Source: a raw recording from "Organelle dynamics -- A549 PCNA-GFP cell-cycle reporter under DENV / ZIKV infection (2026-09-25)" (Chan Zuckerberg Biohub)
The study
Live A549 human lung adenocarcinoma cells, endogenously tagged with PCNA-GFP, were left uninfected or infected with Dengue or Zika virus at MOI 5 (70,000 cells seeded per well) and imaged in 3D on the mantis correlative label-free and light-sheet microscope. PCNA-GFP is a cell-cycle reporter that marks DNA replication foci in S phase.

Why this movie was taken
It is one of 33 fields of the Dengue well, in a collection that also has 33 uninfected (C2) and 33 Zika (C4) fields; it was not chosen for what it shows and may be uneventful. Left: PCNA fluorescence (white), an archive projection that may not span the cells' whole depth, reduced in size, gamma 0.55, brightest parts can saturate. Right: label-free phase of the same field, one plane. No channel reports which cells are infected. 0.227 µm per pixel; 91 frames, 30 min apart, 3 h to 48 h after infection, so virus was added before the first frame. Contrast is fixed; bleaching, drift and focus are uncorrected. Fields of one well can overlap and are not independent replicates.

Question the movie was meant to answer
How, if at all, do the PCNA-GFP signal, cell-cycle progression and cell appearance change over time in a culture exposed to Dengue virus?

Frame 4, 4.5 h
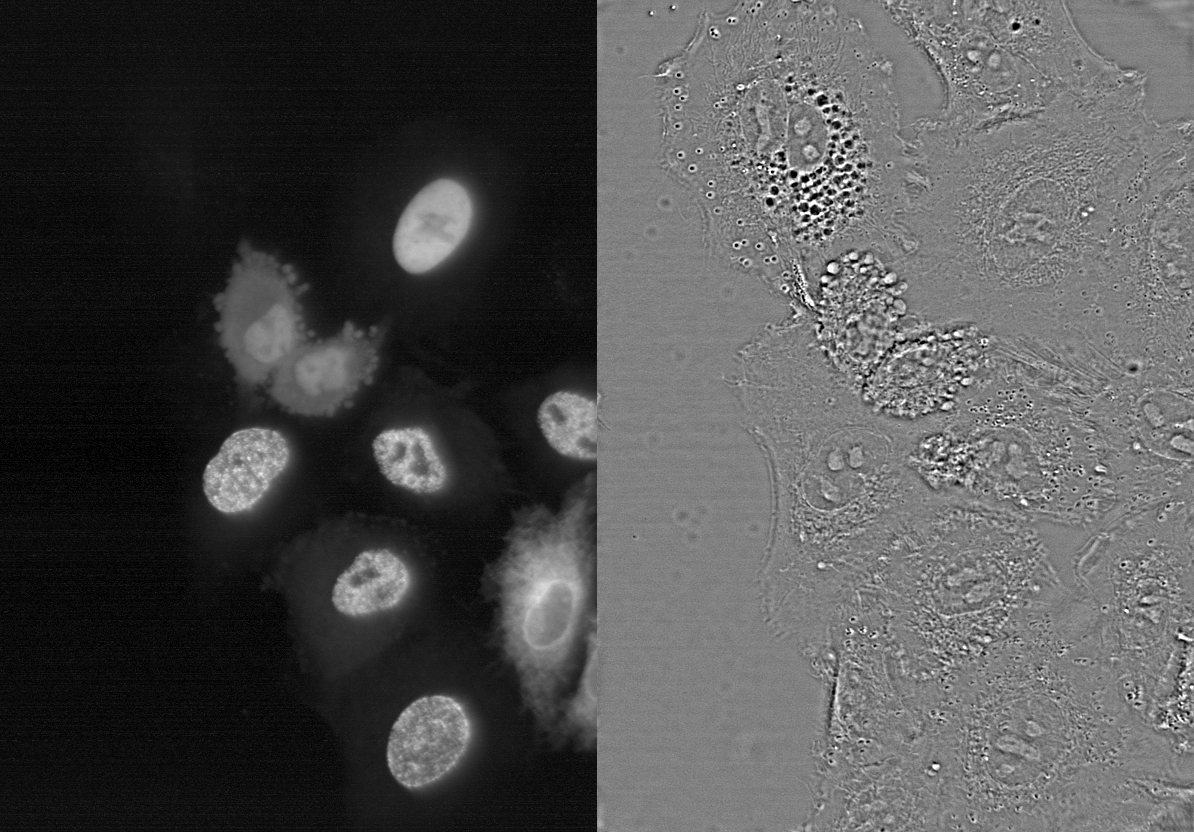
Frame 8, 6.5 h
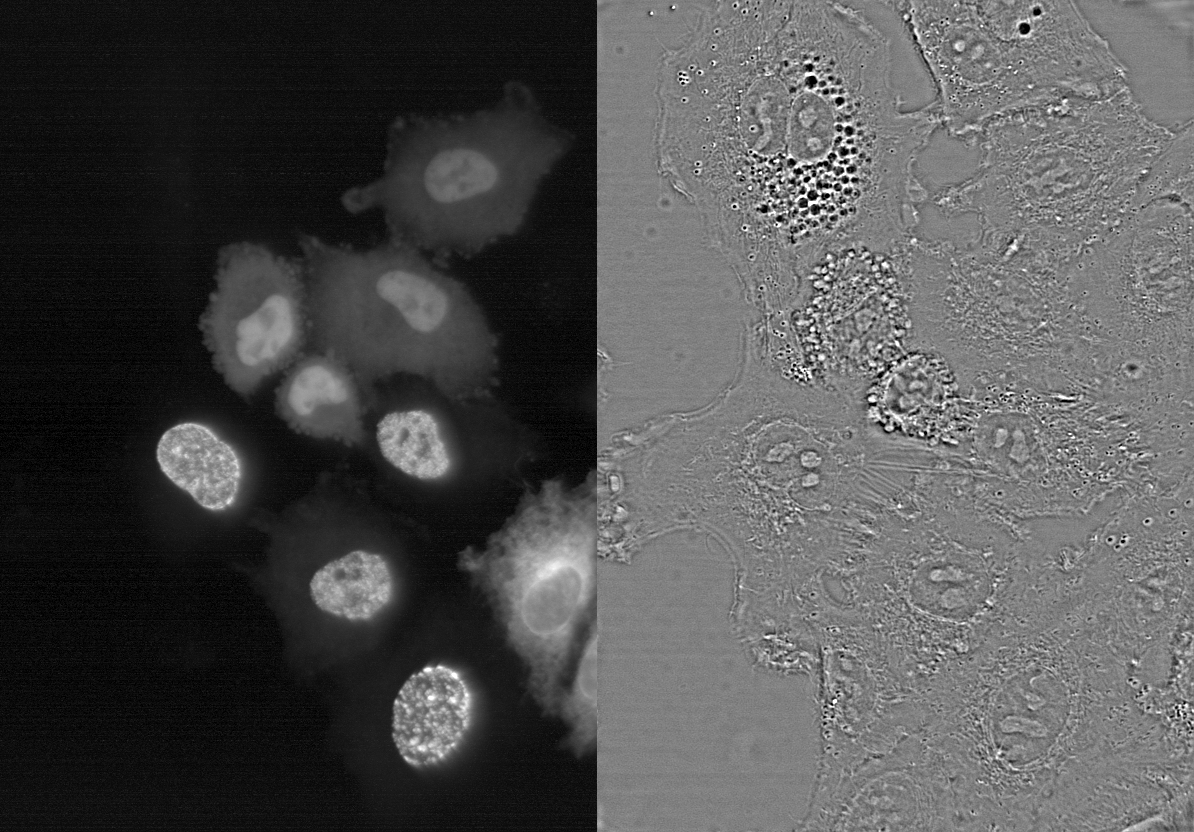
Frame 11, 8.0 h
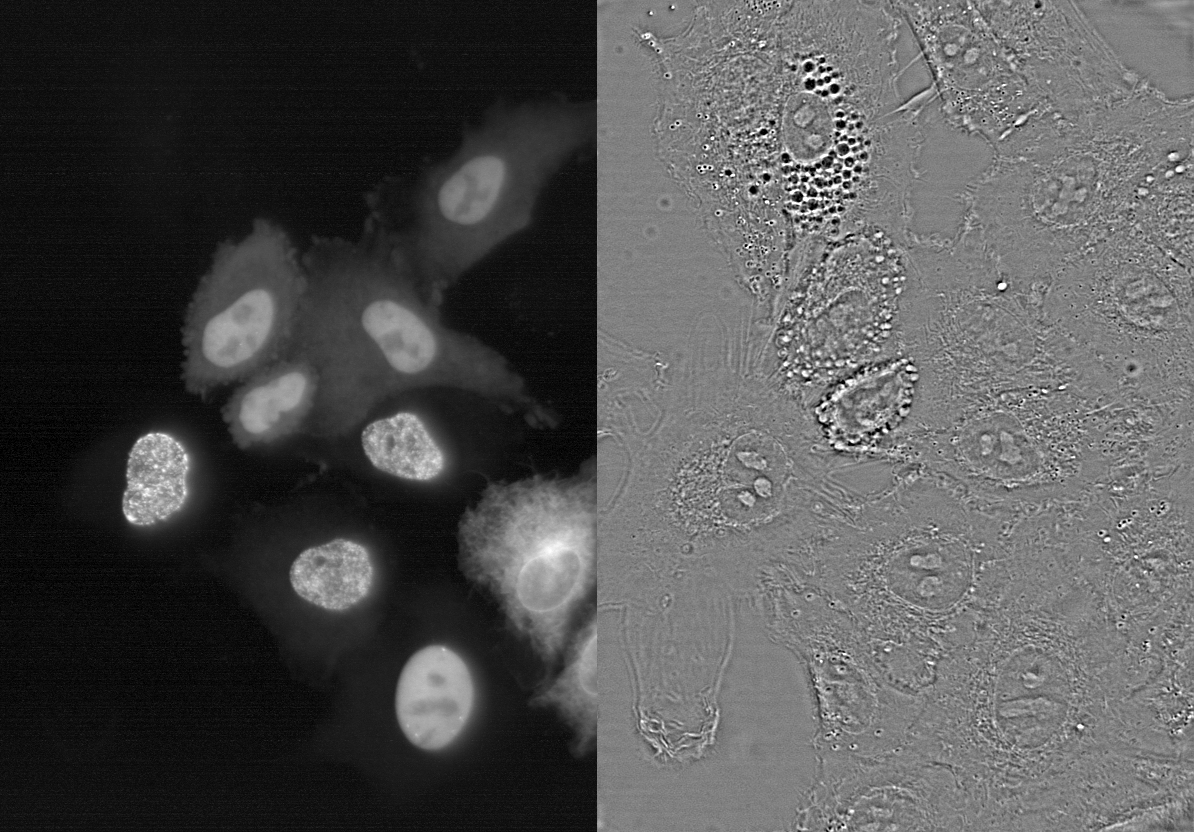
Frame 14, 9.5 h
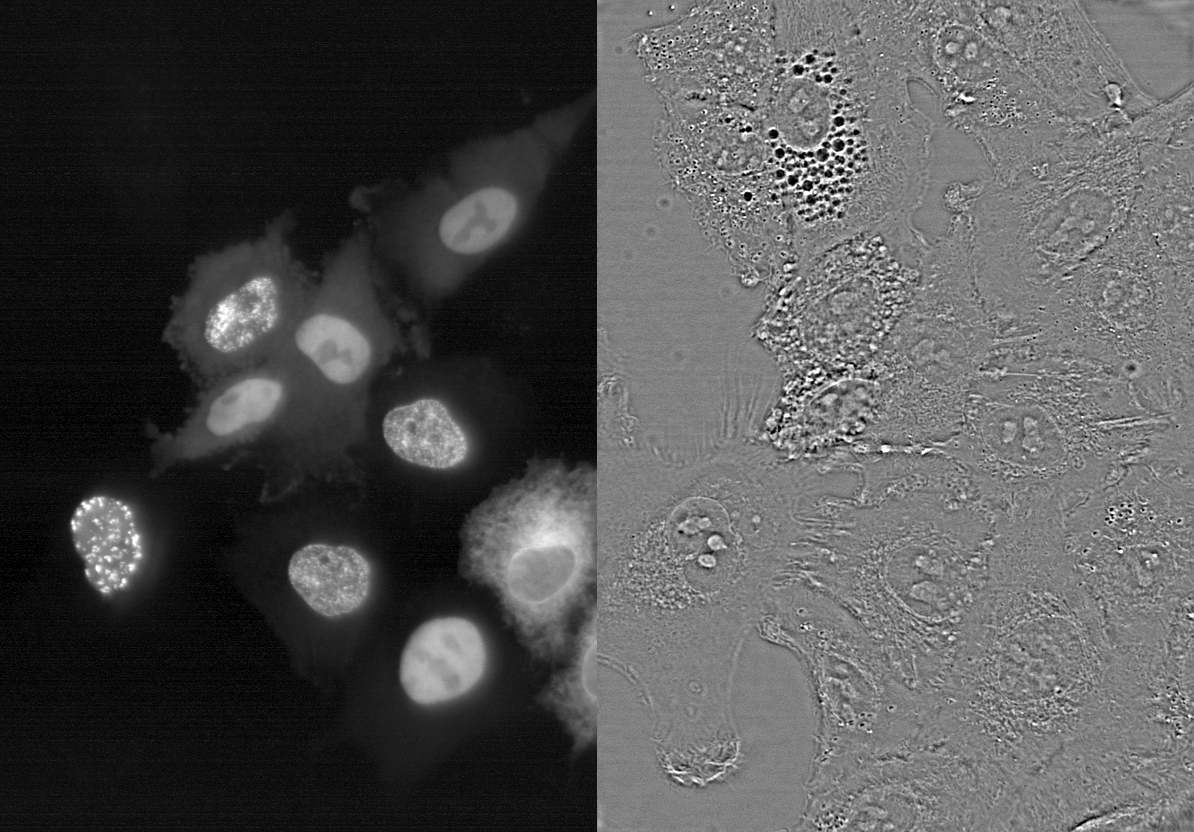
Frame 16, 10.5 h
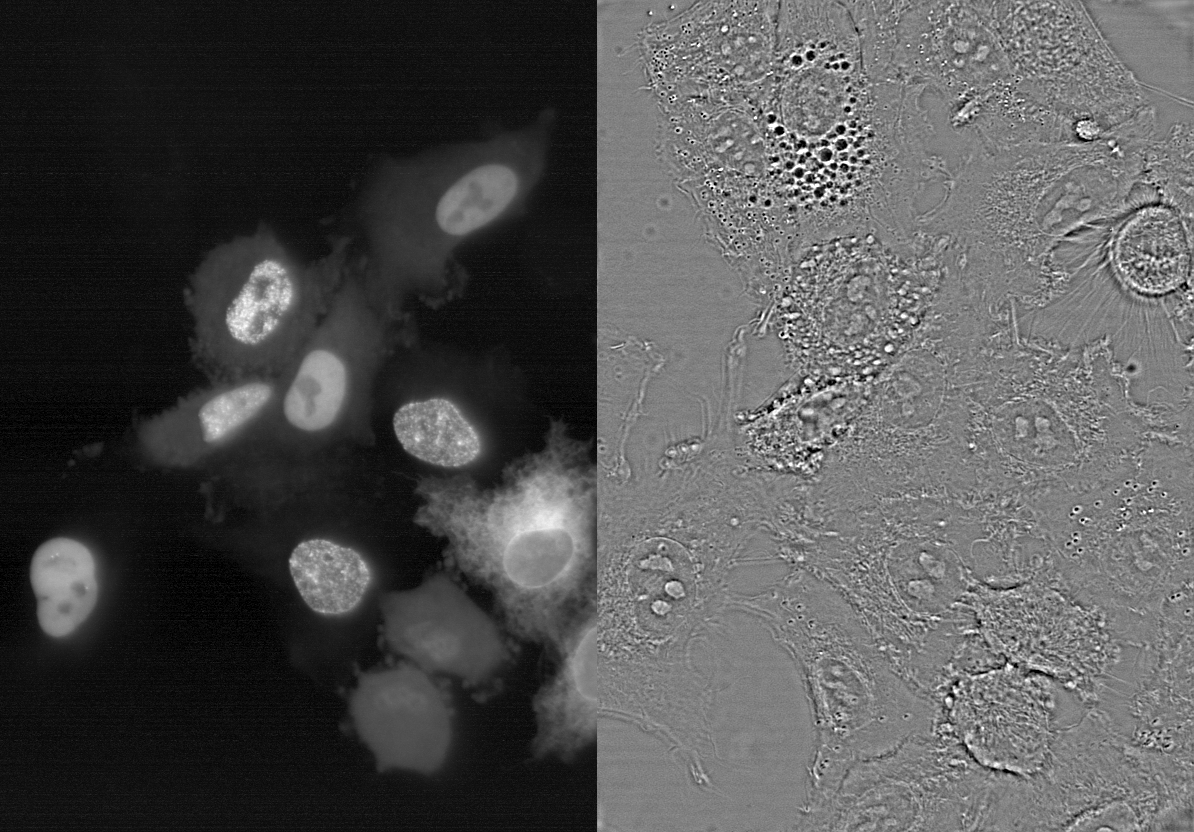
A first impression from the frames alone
An interphase cell keeps PCNA out of its nucleus for about ten hours, then moves it in, apparently in step with its neighbour. Seen: from 3.5 to about 13 h an intact, bright-rimmed nucleus is dimmer than a reticular, ER-like zone around it. By 14.5 h the nucleus has brightened, and by 20.5 h it saturates while the reticular signal fades. The edge neighbour fills over the same period. Established: PCNA is normally mostly nuclear in cycling cells. Inference: the opposite trends suggest redistribution rather than new synthesis alone. The similar timing and brightness suggest sisters born just before recording, with extremely delayed import or cytoplasmic tethering, which the compact ragged cell at 3 h would fit. The second bright cell later divides, and PCNA is nuclear again within about an hour, so the retention is not a fixed property of its tag. It is already present at 3.5 h, so Dengue is an unlikely cause.

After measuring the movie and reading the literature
Green signal leaves ER mesh and fills nuclei
In one dengue-exposed field, two very bright neighbouring cells start with a green signal in a mesh and nuclear rim that looks like the endoplasmic reticulum, and at about 13 hours after virus both nuclei start to fill; the signal does not behave like ordinary PCNA, but what it is, and whether the virus releases it, is untested.

Missing tests first. No infection marker exists, no bright reticular cell was found in the two uninfected, one Zika or two further dengue movies opened, and protein identity and cleavage cannot be read from images. My tool budget is used up, so these stay untested, and any causal role of dengue is inference.

What is seen: 2 of 2 very bright cells in this field, both at its right edge, begin with an ER-like mesh and, at least in A, a sharp nuclear rim. Both nuclei start to fill at about 13-13.5 h. A goes from 0.34 at 13 h to 0.82 at 17.5 h before clipping, and B from 0.31 at 12.5 h to 0.84 at 20.5 h. A's mesh later falls about five-fold; B's loss was not shown by measurement. Both had brief earlier nuclear excursions to about 0.43. A's nucleus doubled before its mesh fell, and local total rose about 40%, so the trends are not simply opposite and added signal is not excluded. The two may be sisters, hence one event.

Is it PCNA? Probably not in normal form. At frames 25-31 nucleus A is even across nucleoli visible in phase, beyond the 1st percentile of CV and the 95th of the hole measure among 218 non-independent nucleus observations. At frames 20-24 and 85-91 it is less distinctive. No foci appear in unsaturated frames, but clipping hides part of the cycle. Endogenous PCNA in print is nuclear in interphase with S-phase foci. Against me, late daughters on the supplied sheets stay diffuse for hours, so slow refilling does occur in this culture, though without mesh or rim.

The nearest opened work is FlavER (PMC9640912): an ER-anchored protein cut by dengue protease, nuclear from about 8 h, half-maximal near 14 h, unchanged in mock. A similar A549 Zika reporter is not cut by DENV-2. I give about 45% to such a reporter line mixed in, 25% to an off-target fusion and 13% to tethered PCNA. What remains new is only the unrecorded appearance in two cells.

Could the data handling produce it? The projection adds ER above and below to the nuclear reading, may hide nucleolar holes, and can change totals as cells flatten. Eight-bit clipping hides late values. The crop clips B. None readily makes a resolved rim vanish as the nucleus overtakes the mesh. All 91 frames exist; measurements used frames 2-45 without averaging in time.

Next: score reticular cells in all uninfected fields, sequence GFP junctions, stain viral protein. Until then, exclude such cells from PCNA cell-cycle counts.

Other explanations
1. Off-target or truncated knock-in giving a GFP fusion to an ER/envelope protein that later releases a nuclear part, about 25%. For: rare, bright, no foci, sister-like pair. Against: needs a release step. Not separable here from the leading view.
2. PCNA-GFP tethered or import-blocked after mitosis (first reader), about 13%. For: line is PCNA-GFP; compact early cell; late daughters in this same field (divisions near 30, 31 and 44 h on the supplied sheets, not measured) stay diffuse for hours, so slow nuclear refilling does occur here. Against: those are diffuse, without mesh or rim; earlier daughters (divisions near 4, 5.5 and 10.5 h) are nuclear within about 1-3 h; A fills its nucleoli; B was nuclear within about 1 h of its own division.
3. Dengue changes nuclear import, e.g. nucleoporin cleavage, about 7%. For: reported nucleoporin cleavage (abstract). Against: does not explain the ER-like state at 3.5 h.
4. New synthesis of a nuclear protein, about 5%. For: disc total up about 40%, nucleus rises before reticulum falls. Against: A's reticulum then falls about five-fold.
5. Artefact, about 5%: see the projection note in the report. Against: rim resolved over more than 20 frames, one flat cell in phase, rise precedes saturation.
Shared ancestry as the cause of the matched timing cannot be excluded under any of these.

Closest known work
PMC9640912 (opened), nearest: FlavER, ER-anchored fluorescent protein with NLS, released by DENV/ZIKV/YFV protease. Same: ER-to-nucleus move, similar hours after virus. Differs: designed reporter, U2OS, infection and mock controls. Left as new here: only that an unrecorded look-alike occurs in 2 cells of a PCNA-GFP culture.
PMC5850402 (opened): NLS-GFP reporter in A549, moves from 8-9.5 hpi with Zika, not cut by DENV-2.
PMC11203561 (opened): same design for SARS-CoV-2 PLpro.
PMC5464964 (opened): endogenous mRuby-PCNA is nuclear in interphase with S-phase foci; goes to cytoplasm at envelope breakdown; no ER state in passages read.
PMC7354628 (abstract only): DENV/ZIKV protease cleaves nucleoporins.
PMC4342618 (Medin 2015): could not be opened. Pahmeier 2021: not found; known by citation only.

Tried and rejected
Five other movies searched at normal and low display range: no clear case; frames were sampled, not all 91 viewed. The bright Zika cell was rejected as a match: nuclear from frame 1, nucleolar holes and fine foci; it also shows that a bright nucleus can still show holes. Mass balance abandoned after 18.5 h (clipping). The texture test found cell A blind, so it can find a positive, but its early and late values lie close to the PCNA range. Searches for ER-held PCNA found nothing matching. Bleaching not measured; it cannot brighten a nucleus. Frame 1 was not shown to be just after mitosis. The remaining uninfected movie (C2 0159) could not be opened within the limit.

